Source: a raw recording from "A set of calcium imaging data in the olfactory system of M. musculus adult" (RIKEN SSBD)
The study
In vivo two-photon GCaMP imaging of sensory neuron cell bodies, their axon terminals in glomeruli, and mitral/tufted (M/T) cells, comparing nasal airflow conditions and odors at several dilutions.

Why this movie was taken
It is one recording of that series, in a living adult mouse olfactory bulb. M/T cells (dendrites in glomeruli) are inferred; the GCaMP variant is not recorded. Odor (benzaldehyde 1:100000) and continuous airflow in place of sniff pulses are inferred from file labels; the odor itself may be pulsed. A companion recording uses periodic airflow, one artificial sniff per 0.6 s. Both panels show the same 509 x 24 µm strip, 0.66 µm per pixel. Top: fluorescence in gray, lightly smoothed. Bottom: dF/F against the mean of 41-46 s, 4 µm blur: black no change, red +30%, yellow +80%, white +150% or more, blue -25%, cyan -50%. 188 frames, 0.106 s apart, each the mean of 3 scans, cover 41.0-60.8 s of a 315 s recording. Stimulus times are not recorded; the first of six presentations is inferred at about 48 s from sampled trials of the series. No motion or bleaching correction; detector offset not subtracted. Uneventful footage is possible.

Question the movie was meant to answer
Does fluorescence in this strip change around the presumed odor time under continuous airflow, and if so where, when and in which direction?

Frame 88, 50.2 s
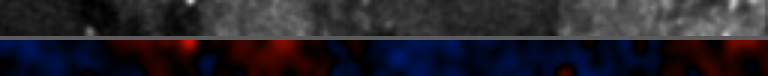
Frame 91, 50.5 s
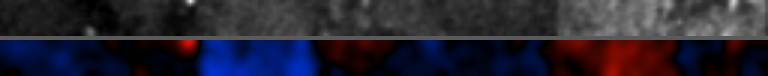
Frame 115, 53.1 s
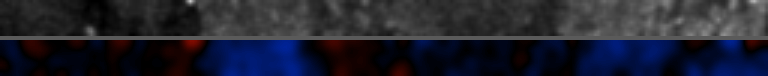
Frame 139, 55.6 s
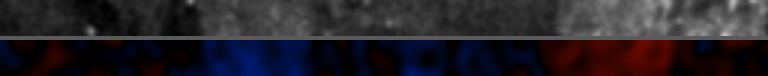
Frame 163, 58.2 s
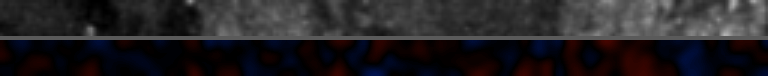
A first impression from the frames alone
Seconds-long undershoot that does not simply scale with excitation. Frames show the strongest glomerulus falling past baseline within sharp borders to about -15%, holding there to about 52.0 s and recovering unevenly over several seconds. The third glomerulus, which reached about +80%, shows no comparable sustained undershoot and even rises at 50.5 s. The dim-end glomerulus, which reached only about +30%, sits about 5% low until 51.0 s. Established knowledge: calcium below baseline requires resting activity or resting calcium entry, and GABA-B receptors can suppress receptor-axon release. Inference: suppression may be specific to the glomerulus or to its receptor type rather than set by response size, so tonic drive, adaptation or inhibition may differ between glomeruli.

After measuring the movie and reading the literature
After odor, one glomerulus temporarily stops following sniffs
After a brief odor response, one unit of the mouse olfactory bulb fell below its resting calcium level for several seconds in both recordings, and in the one with artificial sniffs its sniff-by-sniff signal dropped to about a third before returning, but whether this is peculiar to that unit or just follows from its bigger response is not settled.

Mitral/tufted dendrites in a bulb glomerulus can be driven by airflow as well as odor. The question was whether the dip after odor is real, and whether its depth is peculiar to a glomerulus.

What speaks against the stated interpretation comes first. In this movie undershoot per unit excitation does not separate the strongest glomerulus (G1, 0.087±0.008) from the third (G3, 0.055±0.027). In the companion, G3 keeps 0.70 of its sniff amplitude over 2.4 s; scaling from G1 (0.45) predicts about 0.72. That match supports response size, though G3 drifts as low as 0.70 without odor. More presentations, axon imaging and drug tests were not available.

The dip itself is real in 2 of 2 movies. G1 crosses baseline at about 50.3 s, stays near -29% until 52 s and recovers with a time constant of 1.9 s. An independent decode of the dF/F panel gives -15%, as the reader saw, diluted by offset. The change fills G1 evenly and flanking structures are unchanged. A few percent is slow drift, present before odor. The dim-end glomerulus was misread as weak: in gray it rises 129%, like G3, and dips about 20%, recovering faster.

Two results favour glomerular differences. The dim end undershoots more per excitation than G1 (0.134±0.013), and in the companion G3's mean hardly dips (0.028±0.064 of excitation v 0.342±0.011). Each rests on one presentation, and a threshold would explain the second.

The companion adds what still frames could not show. G1's sniff-locked amplitude drops to about 0.3 of normal and returns within about 4 s, under three intensity scalings, while the dim end stays at 0.95-1.05 and the quiet zones at 0.91-1.05. Three-scan averaging and blur would not do this in one region only. So G1 probably loses airflow-driven activity for seconds (inference); a calcium or indicator after-effect is less likely but untested.

The cause is untested. Receptor-neuron adaptation would confine the loss to one glomerulus, and reduced glutamate often accompanies sub-baseline M/T calcium. But G3 weakens more between its two odor peaks than G1 and undershoots less, so adaptation alone is untidy. Intraglomerular inhibition remains.

The nearest paper opened, PMC13066794, already reports post-odor suppression of excited M/T glomeruli. What may be left is the transient loss of sniff amplitude after a brief dilute odor, in one glomerulus of one recording. The probable source paper could not be opened and may plot it. The remaining five presentations would decide whether size or identity sets the depth.

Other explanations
1. Undershoot follows response size (linear, threshold or supralinear): probability 0.55. For: main movie does not reject linear scaling; G3's sniff-gain loss matches linear scaling; G3 had half G1's excitation. Against: in the companion, mean undershoot over 1.2 s is 0.028±0.064 of excitation in G3 v 0.342±0.011 in G1, from one presentation, with nulls from overlapping windows; main-movie dim end undershoots more per excitation than G1.
2. Suppression depends on glomerulus identity or receptor type: 0.2. For: the companion mean and the dim-end ratio. Against: the sniff-gain test and the main-movie G1 v G3 test. Each type is represented by one glomerulus.
3. G3 has less sniff-driven drive to lose (0.21 v 0.34 of F0 in G1): likely contributes. It does not explain the dim end, which has 0.42 and no gain loss, but whose odor response was small in that movie.
4. Indicator or calcium-pump after-effect with unchanged firing: 0.1. A lower calcium floor in a cooperative indicator can shrink sniff transients and would also make mean and amplitude recover together; the size and seconds-long duration weaken it but it was not tested.
5. Motion, focus, hemodynamics: below 0.05 for G1. Flanks, texture, sharp borders and mean x-shift of at most 0.4 px argue against. No hemodynamic control exists; unresponsive zones fall 4-8% in the main movie.

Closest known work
NEAREST: PMC13066794 (opened): in mouse Thy1-GCaMP6f M/T glomeruli, odor-excited glomeruli are suppressed after odor offset. Same: the phenomenon. Differs: awake, 5 s odors, population vectors; passages read give no sniff-locked gain and no depth v excitation per glomerulus, and leave concentration scaling untested. Left as possibly new: the seconds-long loss of sniff-locked amplitude in one glomerulus after a brief dilute odor.
PMC8059884 (opened): sub-baseline M/T calcium often accompanies reduced glutamate; adaptation and inhibition are offered as causes. Differs: suppression scored mainly during odor.
PMC4585128 (opened): 30 s odor habituates later M/T glomerular odor responses for minutes, attributed to the periphery, regression slope 1.1 across glomeruli. Differs: long odor, minutes, no sniff-driven resting signal.
PMC13116878 (opened): glomerulus-specific basal and airflow-driven activity. Differs: no brief post-odor undershoot in passages read.
PMC7378796 (opened): sniff-locked activity without odor. Differs: no post-odor loss in passages read.
PMC3610170 (opened): sniff-by-sniff habituation during odor. Differs: no undershoot in passages read.

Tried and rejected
Rejected: motion, focus or global dimming as the main cause of G1's undershoot; black clipping (0 of G1 pixels clipped); choice of display scaling for the sniff-gain loss (three scalings agree); the reader's 'weak dim end with a 5% dip' as a biological contrast. Dropped: raw percentage comparison between glomeruli, and back-calculating the detector offset (inconsistent between regions). Retracted after rechecking: any suggestion that G3's sniff gain speaks for size-independence.
AVERAGING AND EXCERPTING: each frame averages three scans and both panels are smoothed. This lowers sniff amplitude by a constant factor and cannot make it vanish and return in G1 only. The 4 µm blur mixes borders, so I measured interiors. Excerpting matters: one of six presentations and a 5 s baseline cannot give trial variance, and a 24 µm strip samples a slice of each glomerulus in one plane.

